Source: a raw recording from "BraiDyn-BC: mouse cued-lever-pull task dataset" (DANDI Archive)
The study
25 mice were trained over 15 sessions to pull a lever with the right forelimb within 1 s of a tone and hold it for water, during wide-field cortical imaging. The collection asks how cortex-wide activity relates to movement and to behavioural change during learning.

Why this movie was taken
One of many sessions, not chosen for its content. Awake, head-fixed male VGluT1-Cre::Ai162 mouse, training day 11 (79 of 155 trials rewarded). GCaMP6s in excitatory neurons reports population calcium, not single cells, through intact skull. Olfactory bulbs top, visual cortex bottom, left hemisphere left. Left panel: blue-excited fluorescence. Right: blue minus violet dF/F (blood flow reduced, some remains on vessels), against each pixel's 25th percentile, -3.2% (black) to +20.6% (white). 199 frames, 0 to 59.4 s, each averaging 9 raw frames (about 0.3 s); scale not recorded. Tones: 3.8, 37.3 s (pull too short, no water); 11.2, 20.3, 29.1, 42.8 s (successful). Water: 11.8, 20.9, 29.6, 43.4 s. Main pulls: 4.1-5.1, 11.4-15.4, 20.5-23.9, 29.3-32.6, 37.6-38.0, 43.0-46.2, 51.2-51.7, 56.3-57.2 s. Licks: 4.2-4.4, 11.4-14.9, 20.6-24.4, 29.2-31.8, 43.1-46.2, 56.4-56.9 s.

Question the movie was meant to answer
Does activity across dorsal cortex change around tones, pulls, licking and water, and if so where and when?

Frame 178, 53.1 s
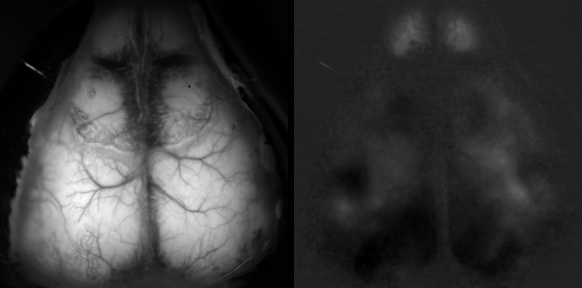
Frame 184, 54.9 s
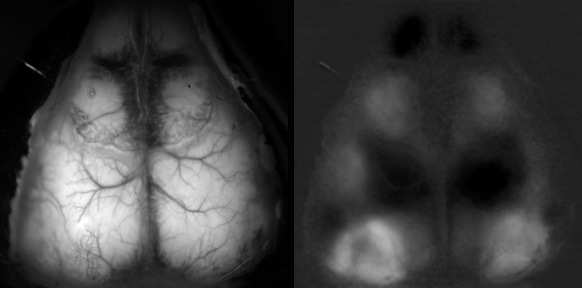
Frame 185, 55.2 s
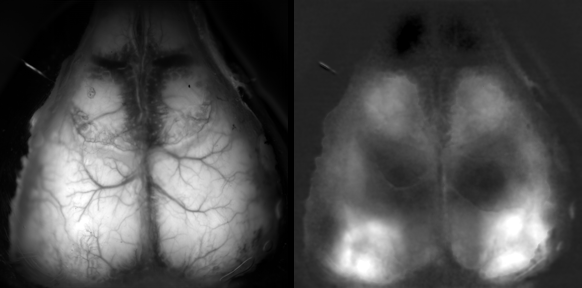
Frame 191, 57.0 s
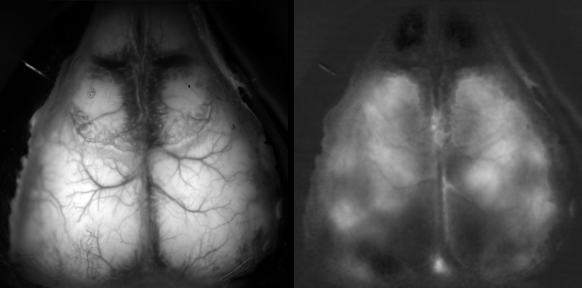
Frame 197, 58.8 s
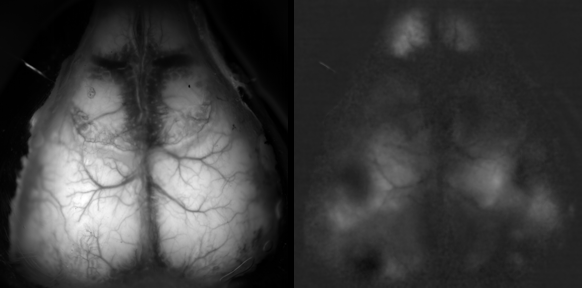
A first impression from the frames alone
Visual activity forms a ring around a dark core that fills inward, with the opposite hemisphere joining late. No logged task event occurs at 54.3 s, yet left visual cortex brightens at a medial arc and smaller lateral edge around a below-baseline core. By 54.9 s the ring is closed and the core partly filled, and by 55.2 s both hemispheres fire strongly. The burst is much weaker by 55.8 s, with posterolateral foci remaining. A ring that fills inward suggests recruitment of higher visual areas around V1 before V1, a retinotopic sequence, or a converging wave. A common arousal drive would be expected to start both hemispheres together, which is not seen at first. Motion edges at 55.2 s may add brightness but do not explain the earlier ring.

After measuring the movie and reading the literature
A ring in visual cortex that fills in
Once, in one awake mouse in a dark box, the left visual cortex lit up as two bands around a quiet core, then as a ring that filled in within a second, and the right side joined about 0.6 s later; the bands may be matching spots of two neighbouring visual maps, but nothing shows that activity travelled or what triggered it.

The observation holds, as one event in one of six movies. At 54.3 s left visual cortex brightened as a strong medial band and a weaker lateral band around a core below baseline (+4.6, +2.7, -1.9%). They closed into a ring by 54.6 s, and the core reached 7.6% and then 16.1% by 55.2 s. The right side stayed flat for two frames and then rose to 8 and 20%. Blue fluorescence alone shows it, violet is nearly flat, shift is at most 0.04 px, and only frame 185 clips white.

The test most needed was whether the ring truly moves inward. It came out against me. Two fixed maps in changing proportion predict band peaks of 49/97 and 54/71, against 48/94 and 54/74 observed. The 2D fit is less complete (R2 0.31-0.78), so movement is possible but not shown. With 0.3 s averages a two-step event and a sweep look alike.

The ring form recurs in 2 of 2 other sessions of this mouse, but there the core fades and does not fill. It was not found in 2 other awake mice by an unaligned detector. Left-right imbalance is common and can favour the right, so the late right side is not special.

What may explain the shape is map geometry. In mice azimuth reverses at the V1/LM border (PMC5218535), so matched positions form two bands on either side of a zone for frontal vision. With the events excluded, local correlations pair medial with lateral sites in mirror order in 2 of 3 sessions, and smoothed noise met the same criteria in 1 of 150 runs. The first two band pairs agree with those maps; later pairs agree only with day 14, by extrapolation, and day 6 shows no clean pairing. This favours paired maps over a ring of higher areas, at about 55%. V1 and LM are inferred from position; no field map exists here.

The trigger is untested. The box was dark, V1 can respond to saccades without retinal input (PMC9534749), and lever contact follows at 55.2 s, so eye movement, stray-light vision and premovement activity all remain. Homotopic V1/LM events are known after picrotoxin (PMC5550430), and the source passages read do not report this one. What remains new is a single drug-free example, whose direction and cause need unbinned frames and the recorded eye and paw videos.

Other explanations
1. Two regions with different latency but no map pairing, or a core suppressed and released late, 30%. For: the two-map mixture; the core falls separately in 2 of 2 other sessions of this mouse. Against: mirror pairing in 2 of 3 sessions.
2. Higher visual areas ringing V1 recruited before V1 (first reader), 10%. For: a ring form. Against: the strongest first band (x about 95-100) lies within the expected V1 extent, judged from position only.
3. Haemodynamic, motion or display artefact, under 3%: blue alone shows it, violet nearly flat, no shift.
4. Epileptiform event, under 3%; amplitude comparable to other bursts here.

Triggers, a separate question and all untested: an image of the paw or stray light, an eye movement, premovement or arousal activity. Arousal alone does not explain the one-sided structured start, but one-sided bursts are common in this mouse (left-right difference up to 8.4 at frames 16-20, right-dominant at frame 143), so the lag needs no special cause. Eye and paw video were not available.

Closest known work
Nearest: PMC5550430 (Rossi 2017; opened, passages). In awake mice, picrotoxin-evoked events begin as standing waves at homotopic V1 and LM sites. Same: paired foci in V1 and a lateral area. Differs: drug-induced from one V1 focus; here no drug, with a gap that fills. What is left as new is only one drug-free example of such a pattern; a standing description may fit here too.
PMC5218535 (Zhuang 2017; opened, passages): azimuth reverses at the V1-LM border. Same geometry, stimulus-driven.
PMC6510533 (Shimaoka 2019; opened, passages): ongoing activity largely bilateral, less so in monocular V1. Compatible with a one-sided start; no fill in the passages read.
PMC9534749 (Miura and Scanziani 2022; opened, passages): V1 responds to saccades without retinal input. Possible trigger; no ring.
PMC12307678 (source; opened, passages): dataset only.

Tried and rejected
- Travelling wave as shown: withdrawn. Two fixed maps give the same peak shift.
- Inward shift as a repeated feature: two-band frames with non-edge peaks are 5 of 198 (main), 9 of 198 (day 14), 9 of 198 (day 6); consecutive pairs occur once in each, narrowing by 10 px (main), 1 px (day 14) and 24 px (day 6, at weak contrast 1.6 and 1.1). Too few to test.
- An earlier automated search hit search limits in most frames and was not used.
- Fixed flank ROIs: partial correlation near zero (0.10, -0.05); scanned seeds showed pairing, so part is choice of method.
- General core lag: rejected, zero-lag peak in 3 of 3 sessions.
- Left always leads: rejected, frame 143 is right-dominant.
- Mirror pairing in the right hemisphere: slope -1.73, r=-0.97 but mean correlation only 0.28, below the 0.3 criterion. Other mice: mixed, unaligned.
- Anaesthetised left-eye flash: no usable map.
- Not possible here: unbinned latency maps, field-sign map, eye and paw video.

